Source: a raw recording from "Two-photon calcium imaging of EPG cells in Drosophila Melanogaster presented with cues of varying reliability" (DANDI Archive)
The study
The authors image EPG (head-direction, or compass) neurons in head-fixed Drosophila walking on an air-supported ball, with a visual stripe and/or wind as cues. They ask how cue reliability shapes the head-direction signal, and how cues are combined and learned.

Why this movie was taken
It is one of many recordings across flies and cue conditions, not chosen for what it shows. Adult female fly 65 (60D05/GCaMP7f) sees a bright stripe rotating in open loop, independent of her turns; its speed, direction and position are not in the file. Two-photon imaging of the protocerebral bridge, which runs across the frame; each half maps all directions. GCaMP7f brightens with calcium. Top: fluorescence, mean of 12 planes. Bottom: rise above each pixel's 20th percentile in this clip; leftover brain movement also shows there. 0-29.88 s, 138 frames (about 0.22 s each, 2 volumes averaged), rigid in-plane motion correction (up to 4.7 raw px), smoothed, fixed contrast, possibly rotated or mirrored, no scale. Cumulative heading (degrees) at 0, 5, 10, 15, 20, 25 and 27 s: 0, 207, 462, 592, 654, 742, 798.

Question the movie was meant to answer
Where in the bridge is EPG calcium activity, and does it change over time, with the fly's turning or otherwise, while the stripe rotates independently?

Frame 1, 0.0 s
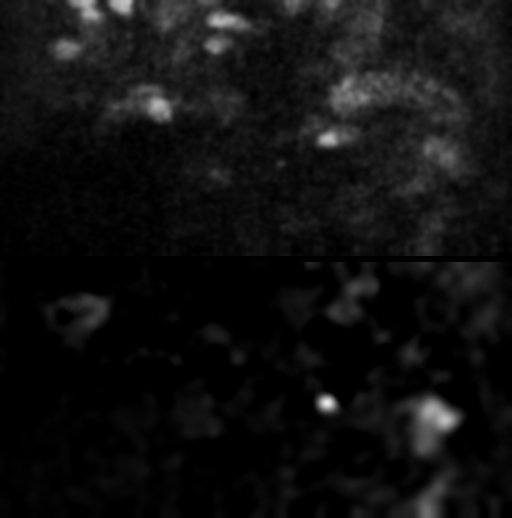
EPG neurons, the fly's compass cells, receive input in the ring-shaped ellipsoid body and send axons to the protocerebral bridge. In other recordings their activity forms one bump on the ring, which the wiring copies as one peak in each half of the bridge (PMC5440168, PMC10881393). Recurrent excitation and broad inhibition are thought to hold it together. Self-motion input, through neurons such as PENs, shifts the bump as the fly turns, while ring neurons carrying visual input anchor it to landmarks. Here the stripe moves regardless of her turning, so the two inputs can disagree; without stripe position, its pull cannot be measured directly.

No starting heading can be read from this first frame. GCaMP7f appears raised in a small medial spot and a broader lateral patch in the same half of the field, with little rise opposite. But another recording from this fly, at another time, opens with the same two patches in the same places (pattern correlation 0.80), and first frames also stand out in other flies. The pattern is therefore probably a start-of-scan effect, perhaps focus still settling, rather than EPG activity. The bright spot in the other half barely exceeds its baseline, so its brightness need not mean current activity. The compact bodies along the upper edge are probably somata; the hollow outline around one fits the same imaging offset.

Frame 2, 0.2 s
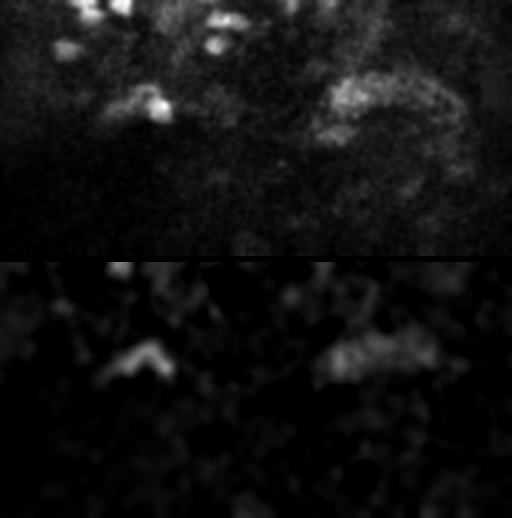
EPG calcium now appears raised in both halves of the bridge, which may be the first usable reading of the bump. The medial spot and lateral patch lose nearly all their excess signal within one frame, while a weaker, broad GCaMP7f rise appears along the arch between them and a narrower one along the short arch in the opposite half. Simultaneous activity in both halves is what the paired wiring predicts, although neither rise forms a compact peak that can be matched to the other.

The switch is too abrupt to be a moving bump. The fly turns 83 degrees in the first second, roughly 18 degrees per frame, so turning would shift the bump by less than half a glomerulus, and GCaMP7f should leave some fading signal behind. The end of a start-of-scan transient, such as focus settling, explains the disappearance better. The first frame's pattern should not be taken as a starting heading, and some of the broad rise here could still reflect that settling.

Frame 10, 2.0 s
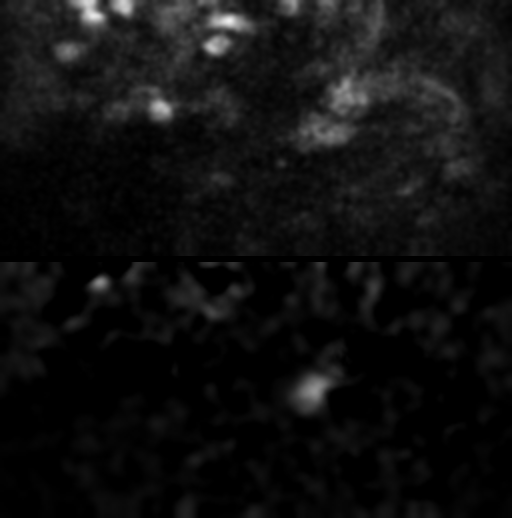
EPG activity in one half of the bridge now behaves like a moving bump. The broad GCaMP7f rise along the arch nearly vanishes at 0.7 s, then rebuilds by 0.9 s at the arch's medial end. It spans two neighbouring sites until, at 2.0 s, only the more medial one is clearly raised. This overlapping handover suggests neighbouring EPG cells being recruited in turn as inhibition silences those left behind. The somata stay nearly in place, making in-plane brain movement a weak explanation.

Her turning is enough to drive this. Sampled heading advances about 120 degrees between 0.2 and 2.0 s, and the centre of activity moves roughly 100 degrees, or a little over two glomeruli if each represents 45 degrees. That is close to what self-motion updating predicts, although the stripe could also contribute.

The opposite half fades by 0.9 s, apart from a brief flicker, and shows no matching peak. Its active glomeruli may be poorly captured.

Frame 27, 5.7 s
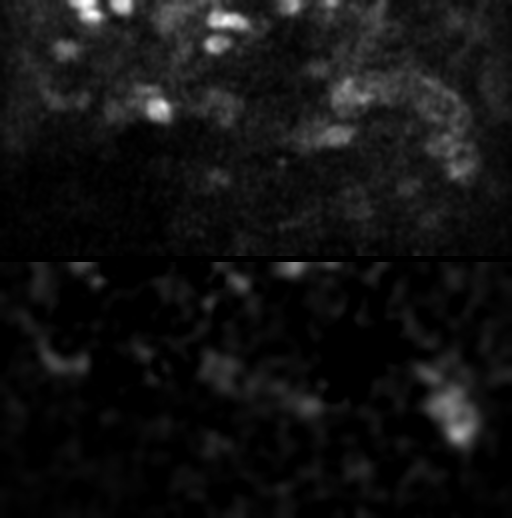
The EPG bump first holds near the medial end of one half of the bridge, then appears at that half's lateral end. Until 5.0 s, the raised GCaMP7f stays at the medial site and adjoining arch. The arch strengthens again by 2.6 s, then the balance returns medially from 3.7 s. After a one-frame flare of the medial arch at 5.2 s, the lateral limb brightens at 5.5 s, and by 5.7 s it is bright and the medial signal nearly gone. The lateral arch stays dark until the limb is already active, so no bump travels across it.

This is probably a step around the ring: the two ends represent neighbouring directions, so a bump moving off one re-enters at the other. The somata barely shift, arguing against brain movement.

Her turning slows to about 22 degrees per second from 2 to 5 s, which partly suits the hold, yet she still covers about 65 degrees while the bump barely moves. From 5.0 to 5.7 s she turns only about 20 degrees, whereas the bump moves roughly two glomeruli, so the stripe's pull or a brief unsampled turn probably helped. Faint rises in the opposite half, at its midline and far lateral ends, may be its weak counterpart.

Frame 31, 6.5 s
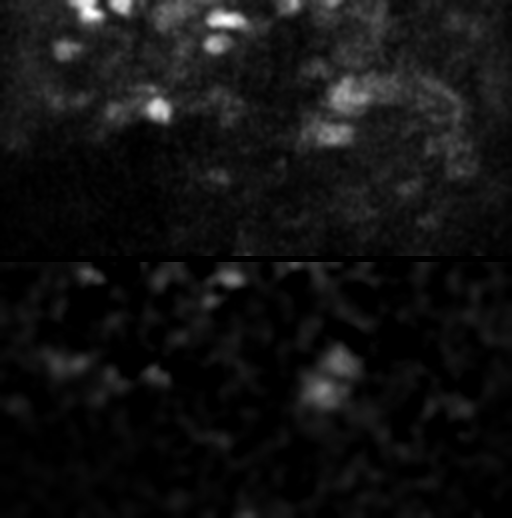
The EPG bump appears to reverse, returning from the lateral end of this half of the bridge to the medial end. GCaMP7f in the lateral limb is strong until 5.9 s, then fades as the medial site rises; both are raised at 6.1 s. The adjoining end of the arch joins by 6.3 s, and by 6.5 s these two neighbours carry the activity while the lateral limb is nearly back to baseline. The middle of the arch never brightens, so this again fits a wrap between ends representing neighbouring directions, with fading calcium lagging behind the newly active cells.

The sequence is opposite to the earlier arch-to-medial-to-lateral order, yet her sampled heading keeps advancing, by 92 degrees between 6 and 7 s, the fastest second so far. Turning in the direction that accompanied the earlier movement should have carried the bump onward, not back by about two glomeruli. The stripe's pull is therefore a good candidate, although a brief counter-turn inside the one-second sampling is not excluded. The opposite half keeps a faint lateral rise without following the shift clearly.

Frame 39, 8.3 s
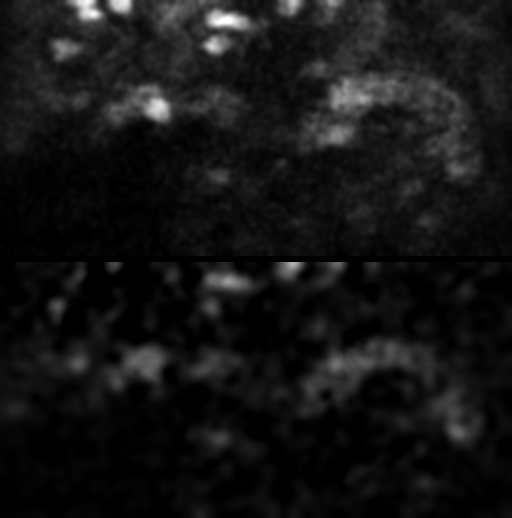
The EPG activity first settles into one compact bump, then spreads into a weak, broad profile. The arch's share of the GCaMP7f rise is mostly gone by 6.8 s, leaving the medial site dominant through 7.4 s. This sharpening fits local excitation with broad inhibition. The hold is not a pause in turning: sampled heading advances 92 degrees from 6 to 7 s and 74 more by 8 s, so about 70 degrees pass while the bump stays put. Either the stripe is opposing her turning or self-motion is poorly integrated here.

At 7.6 s the lateral limb rises while the medial site is still active. The arch joins by 8.1 s, and by 8.3 s activity spans most of this half as the medial site dims. The short arch in the opposite half also brightens, much as at 0.2 s. A bump sweeping quickly, with lingering calcium, could produce this smear, as could weakened competition when stripe and self-motion disagree. Depth movement could contribute, because a few somata also rise slightly, although the medial fall rules out a uniform brightening. No single direction can be read here.

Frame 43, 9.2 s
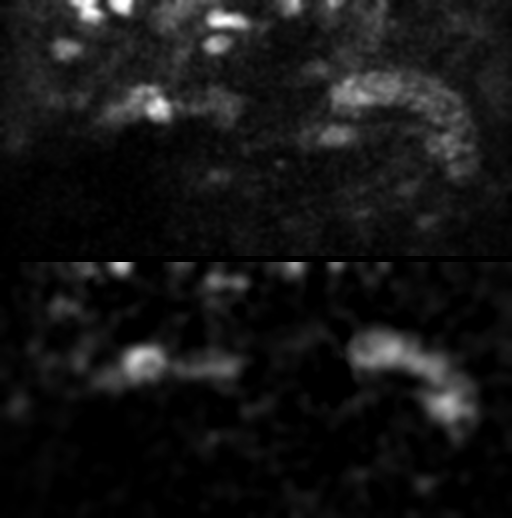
EPG activity reorganizes from the weak smear into a stronger but still broad bump covering the arch and lateral limb of this half of the bridge. At 8.5 s the GCaMP7f rise is concentrated in the arch nearest the medial site. The lateral limb then strengthens from 8.7 s, the medial site falls to baseline by 8.9 s, and by 9.2 s the centre of activity has moved more than two glomeruli laterally. Recurrent excitation is probably rebuilding the active group while inhibition silences the medial cells. Her turning from 8.5 s supplies only about 20 degrees, far too little for this shift, so the stripe or competition between two active sites is a likelier driver.

The opposite half now has a clearer counterpart: its bright spot and the segment toward the midline both rise. Since the same direction maps to different mediolateral positions in the two halves, this pairing is plausible, though glomerulus identities are unknown. Most somata do not brighten alongside the bridge, making depth movement less likely than at 8.3 s. The spot's hollow rim and a modest brightening of somata above that half suggest slight residual motion there.

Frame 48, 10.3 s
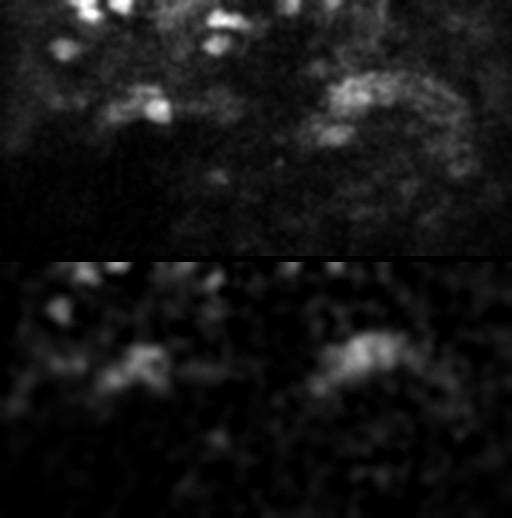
The EPG bump reverses in both halves of the bridge and narrows. Until 9.6 s, the GCaMP7f rise shifts laterally along the arch into the lateral limb, while the segment nearest the midline strengthens in the opposite half. The peak then slides back, to mid-arch by 9.8 s and the medial arch by 10.3 s, as the limb falls close to baseline. Over the same frames, the opposite half's midline segment fades and activity spreads lateral to its bright spot.

One half thus shifts toward the midline and the other away, the same direction across the whole bridge. The known wiring predicts this for one ring bump copied twice, so it strengthens the pairing suggested at 9.2 s. Coordinated handover is hard to explain by brain movement alone, though slight residual motion remains around the spot.

The return spans at least two glomeruli in 0.7 s, whereas her turning supplies only about 23 degrees. A brief fast turn or the stripe's pull could explain it.

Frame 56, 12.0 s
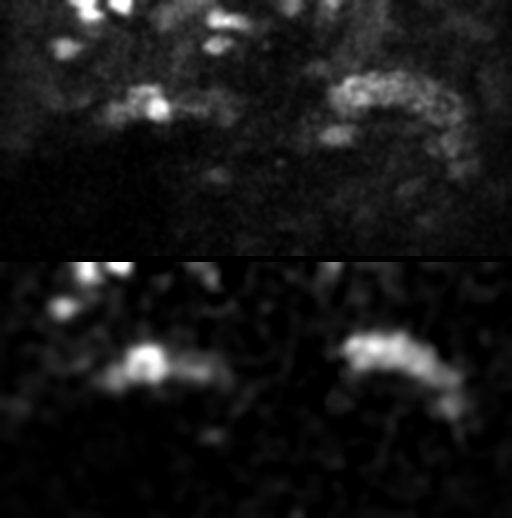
The EPG bump finishes its medial shift, then turns back laterally and strengthens, with both halves of the bridge moving together again. Through 10.9 s, GCaMP7f sharpens on the medial arch and recruits the medial site, while the opposite half stays active around and lateral to its bright spot. From 11.3 s the medial site fades and the lateral limb begins to rise. By 12.0 s activity fills the arch down to the limb, and the opposite half concentrates near its spot and spreads toward the midline.

This second coordinated reversal supports the paired copies of one ring bump proposed earlier. The peak moves about one glomerulus and the centre of activity nearly two, because one flank is lost as the other is gained.

Her turning changes at the same moment. Sampled heading advances 51 degrees from 10 to 11 s, around the medial shift, but only 19 from 11 to 12 s, as the bump swings laterally. Forward turning may thus push the bump medially while the stripe pulls it back. The stronger, broad bump may reflect greater excitatory drive, but lingering calcium could widen it.

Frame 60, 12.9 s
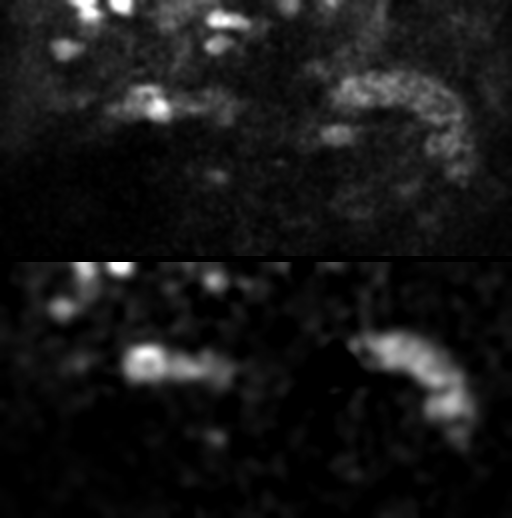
The EPG bump keeps moving laterally in this half of the bridge, and the other half follows. GCaMP7f rises in the lateral limb while the medial end of the arch fades; by 12.9 s activity runs from mid-arch through the limb and the medial site is at baseline. In the opposite half, the flank lateral to the bright spot falls silent as the midline segment strengthens. Excitation is probably recruiting cells on the leading edge while inhibition and calcium decay clear the trailing one. A brief setback in both halves at 12.4 s lasts one frame, so I would not call it a reversal.

The shift is roughly one glomerulus, yet her sampled heading advances only 2 degrees from 12 to 13 s. Net turning therefore cannot have driven it. The stripe's pull is a better candidate, unless a turn and counter-turn cancelled within that second. The direction is also opposite to the early arch-to-medial movement, which accompanied fast turning, so this lateral drift may be what the stripe does to the bump when she is not turning.

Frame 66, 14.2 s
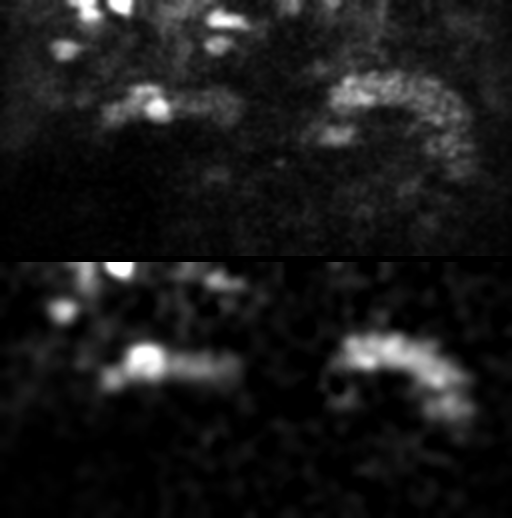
The EPG bump pauses, then starts back toward the midline in this half of the bridge, with the opposite half following. Through 13.5 s the GCaMP7f rise stays from mid-arch into the lateral limb, with only small fluctuations at its medial edge, while the opposite half's midline segment remains raised. From 13.7 s the opposite half begins to tip, as the patch lateral to its bright spot grows and the midline segment dims. On this side the medial arch doubles at 14.2 s while the lateral arch weakens and the limb is little changed, so the bump is gaining a medial flank before losing its lateral one. This third coordinated reversal again fits two copies of one ring bump. The medial site is not clearly recruited; its faint rim around a dark centre suggests residual motion.

The profile is now close to that at 12.0 s, although sampled heading has advanced about 45 degrees since then. Nearly all of that comes after 13 s, when she turns 39 degrees in a second, so renewed turning may be what starts the bump back, with the stripe opposing it. Brief unsampled turns remain possible. The breadth of the bump makes this mostly an exchange of flanks, probably less than one glomerulus.

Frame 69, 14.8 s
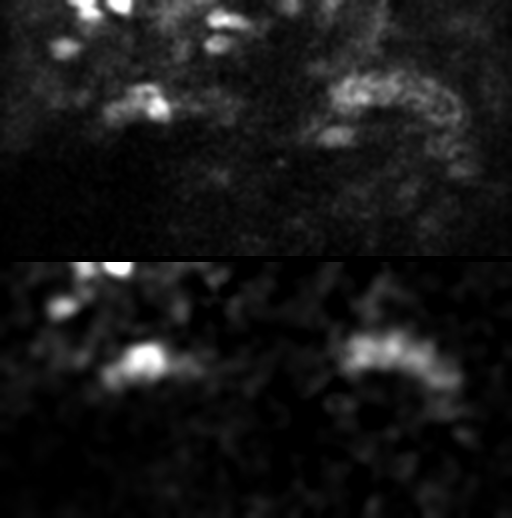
The EPG bump completes the medial shift begun at 13.7 s mainly by shutting off its trailing flank. GCaMP7f in the lateral limb falls steadily and is close to baseline by 14.8 s, leaving activity along the medial and middle arch. In the opposite half, the midline segment fades over the same frames while the bright spot and its lateral neighbour stay raised. This matched trimming again fits two copies of one ring bump. Inhibition has probably silenced these cells, with the gradual fade partly reflecting calcium decay.

No new cells clearly join ahead: the medial site stays near baseline, and the arch's medial end is brightest at 14.4 s but does not advance. The bump is therefore narrowing more than travelling. Her average turning would supply only about 15 degrees, enough for this small change, although the stripe could contribute. The arch is also dimmer by 14.8 s, perhaps from weaker drive, but a soma above the bridge loses signal too, so slight depth movement could contribute.

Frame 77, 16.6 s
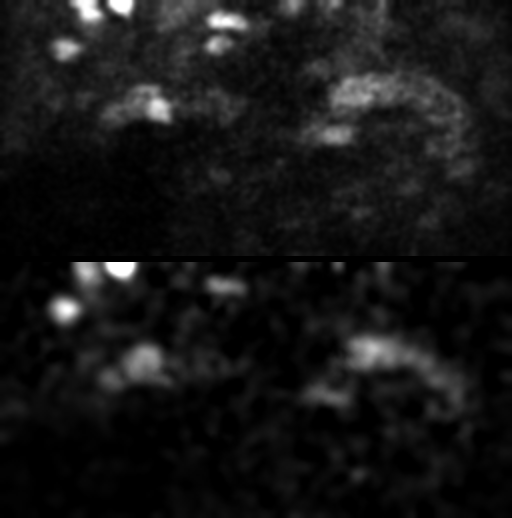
The EPG bump mostly holds its place, then weakens in both halves of the bridge. Through 15.9 s the GCaMP7f rise stays on the medial and middle arch, strongest around 15.7 s, while the opposite half remains active at its bright spot and just lateral to it. Recurrent excitation is probably sustaining the same cells. Her turning is slow and steady, about 17 degrees per second or 30 degrees here, so self-motion alone would move the bump by less than one glomerulus. If the stripe kept rotating, it was not clearly dragging the bump along.

From 16.4 s the spot dims sharply and the arch fades, most noticeably in its middle. Reduced excitatory drive could do this. Somata stay bright or brighten, arguing against a uniform loss of signal, though not against depth movement. At 16.6 s the medial site begins to rise beside the persisting medial arch, perhaps the start of a medial shift, but the opposite half shows no clear matching lateral gain.

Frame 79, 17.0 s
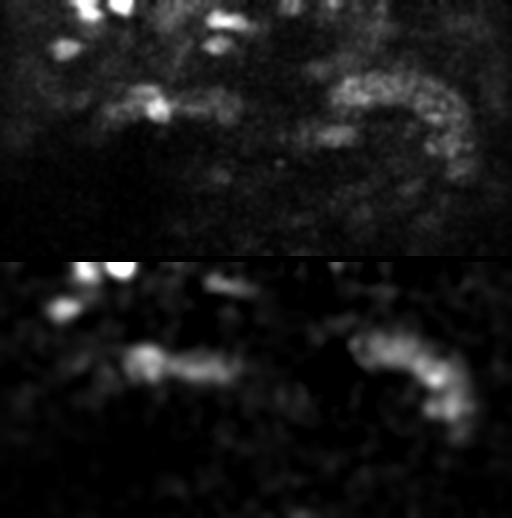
The EPG bump recovers from its brief weakening and moves laterally in this half of the bridge, with the opposite half following. At 16.8 s the GCaMP7f rise strengthens on the medial arch and already extends into the lateral limb. By 17.0 s the medial arch dims and the peak lies where the arch meets the limb. In the opposite half, the patch lateral to the bright spot fades while the midline segment fills in. This matched handover again fits two copies of one ring bump, and the somata stay nearly in place.

The medial site's rise at 16.6 s was therefore not the start of a sustained medial shift; it is gone one frame later, leaving a faint rim that suggests residual motion.

The shift is probably one to two glomeruli in 0.4 s, whereas her turning supplies only about 5 degrees. A brief unsampled turn or the stripe's pull is more likely. The remaining medial arch signal may be partly lingering calcium.

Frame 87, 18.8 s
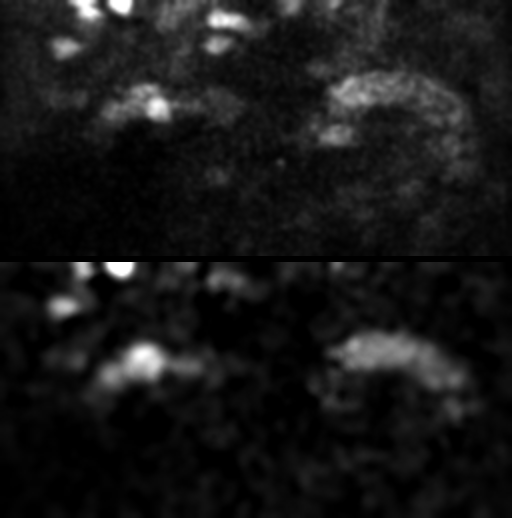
The EPG bump finishes its lateral shift, holds for about half a second, then swings back toward the midline in this half of the bridge, again with the opposite half following. By 17.2 s the medial end of the arch is silent, and GCaMP7f peaks where the arch meets the lateral limb through 17.7 s, while the opposite half's midline segment stays raised. From 17.9 s the limb fades and activity creeps medially. The bump is weakest at 18.5 s, then rebuilds along the medial and middle arch by 18.8 s, as the opposite half swaps its midline segment for the patch lateral to its spot. The dip probably reflects old cells being silenced before new ones are fully recruited.

The profile is close to that at 14.8 s, although sampled heading has advanced about 50 degrees. The bump is therefore not simply adding up her turning. Nor does this back-and-forth look like steady dragging by a constantly rotating stripe; competition between the two, or brief counter-turns, is more likely.

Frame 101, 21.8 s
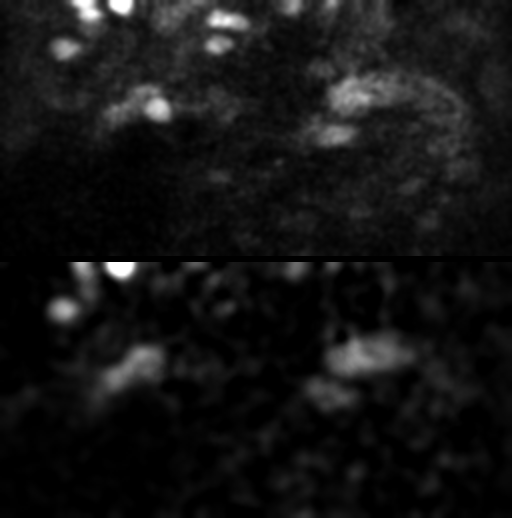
The EPG bump swings laterally and then back toward the midline in this half of the bridge, and the other half again moves with it. Through 19.2 s it holds on the medial and middle arch. By 20.3 s the medial arch is silent and GCaMP7f peaks in the lateral arch, reaching the limb, while the opposite half loses its lateral patch and extends toward the midline. From 20.7 s the sequence reverses, with a brief lateral setback at 21.2 s. By 21.8 s the limb and lateral arch are near baseline, the medial arch is active, and the opposite half has exchanged its midline segment for the lateral patch.

The medial site joins by 21.4 s and stays raised. Unlike its hollow rim at 19.8 s, this is probably real recruitment, much as at 10.9 s.

Her turning supplies about 15 degrees on the way out and 34 on the way back, both in the same direction, so it cannot explain the reversal alone. The faster turning again goes with the medial return and the slower with the lateral swing, which would suit self-motion and the stripe pulling opposite ways; brief counter-turns remain possible. The smaller total signal at 21.8 s could reflect a narrower bump or weaker drive.

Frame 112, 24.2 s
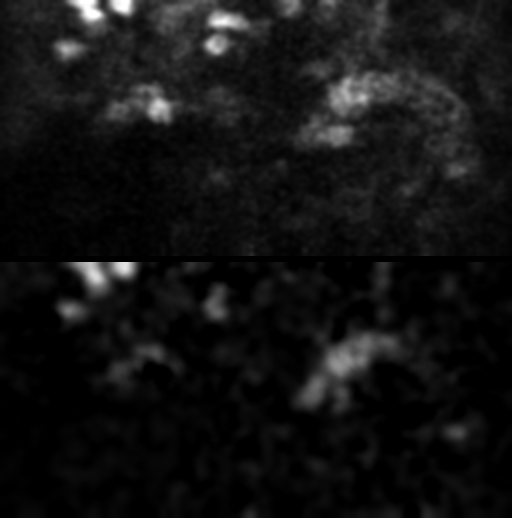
The EPG bump holds its place in both halves of the bridge for about two seconds, and then the two halves stop matching. Through 23.8 s the GCaMP7f rise stays on the medial arch, with only weak, fluctuating signal at the medial site, while the opposite half remains active at its bright spot and lateral patch. Recurrent excitation is probably sustaining the same cells. She turns only about 27 degrees in this stretch, so little movement is expected from self-motion; if the stripe kept rotating, it did not drag the bump along.

By 24.2 s the opposite half has nearly lost its rise, while activity on this side extends from the medial arch into the midline side of the medial site. A true medial shift should strengthen the opposite lateral patch instead. The spot has fallen to baseline, and nearby somata change brightness and shape, so brain movement, probably partly in depth, is the likelier cause. The similar spot dimming at 16.6 s may therefore also owe more to movement than to weaker drive.

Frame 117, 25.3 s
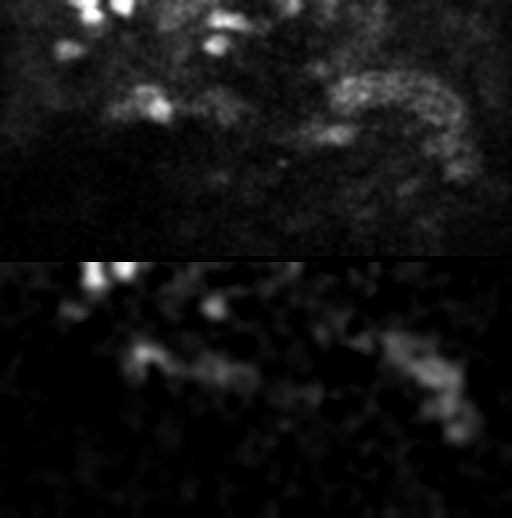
The EPG bump swings laterally in this half of the bridge, and the opposite half matches it again. Through 24.6 s the GCaMP7f rise stays on the medial arch, reaching the medial site and gradually spreading to mid-arch. The bump weakens at 24.9 s, extends from the middle arch into the lateral limb by 25.1 s, and by 25.3 s has left the medial arch and site near baseline. In the opposite half, activity first returns just lateral to the bright spot, then spreads into the midline segment. The two copies of the bump had probably never truly separated.

The medial site's signal lasts about 0.9 s and disappears with the bump's trailing flank, so part of it was probably real activity, more than the previous note allowed. The spot stays dark within a bright rim, so residual movement persists there.

Most of the shift, probably two to three glomeruli, takes about 0.4 s, whereas her turning supplies less than 5 degrees. A brief fast turn or the stripe's pull is more likely.

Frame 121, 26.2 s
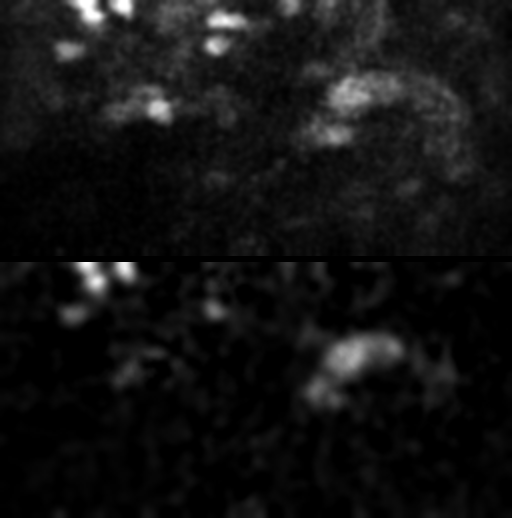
The EPG bump reverses again, sweeping from the lateral limb to the medial arch in about 0.7 s. At 25.5 s GCaMP7f still peaks in the lateral arch. By 25.7 s a weaker rise spans almost the whole arch as the limb's tip fades, and by 26.0 s the medial arch dominates over a lateral remnant. At 26.2 s activity is compact on the medial and middle arch and has recruited the medial site. The broad stage could be a fast sweep or new cells taking over while calcium lingers in the old ones; at this frame rate the two look alike.

The opposite half loses most of its midline segment by 25.7 s and keeps only a faint lateral patch by 26.2 s. That direction fits two copies of one bump, but its strength does not match, perhaps from poor capture or slight depth movement.

Her turning supplies only about 13 degrees, against probably three glomeruli, and cannot explain both directions of this swing. A brief counter-turn or the stripe's pull is more likely.

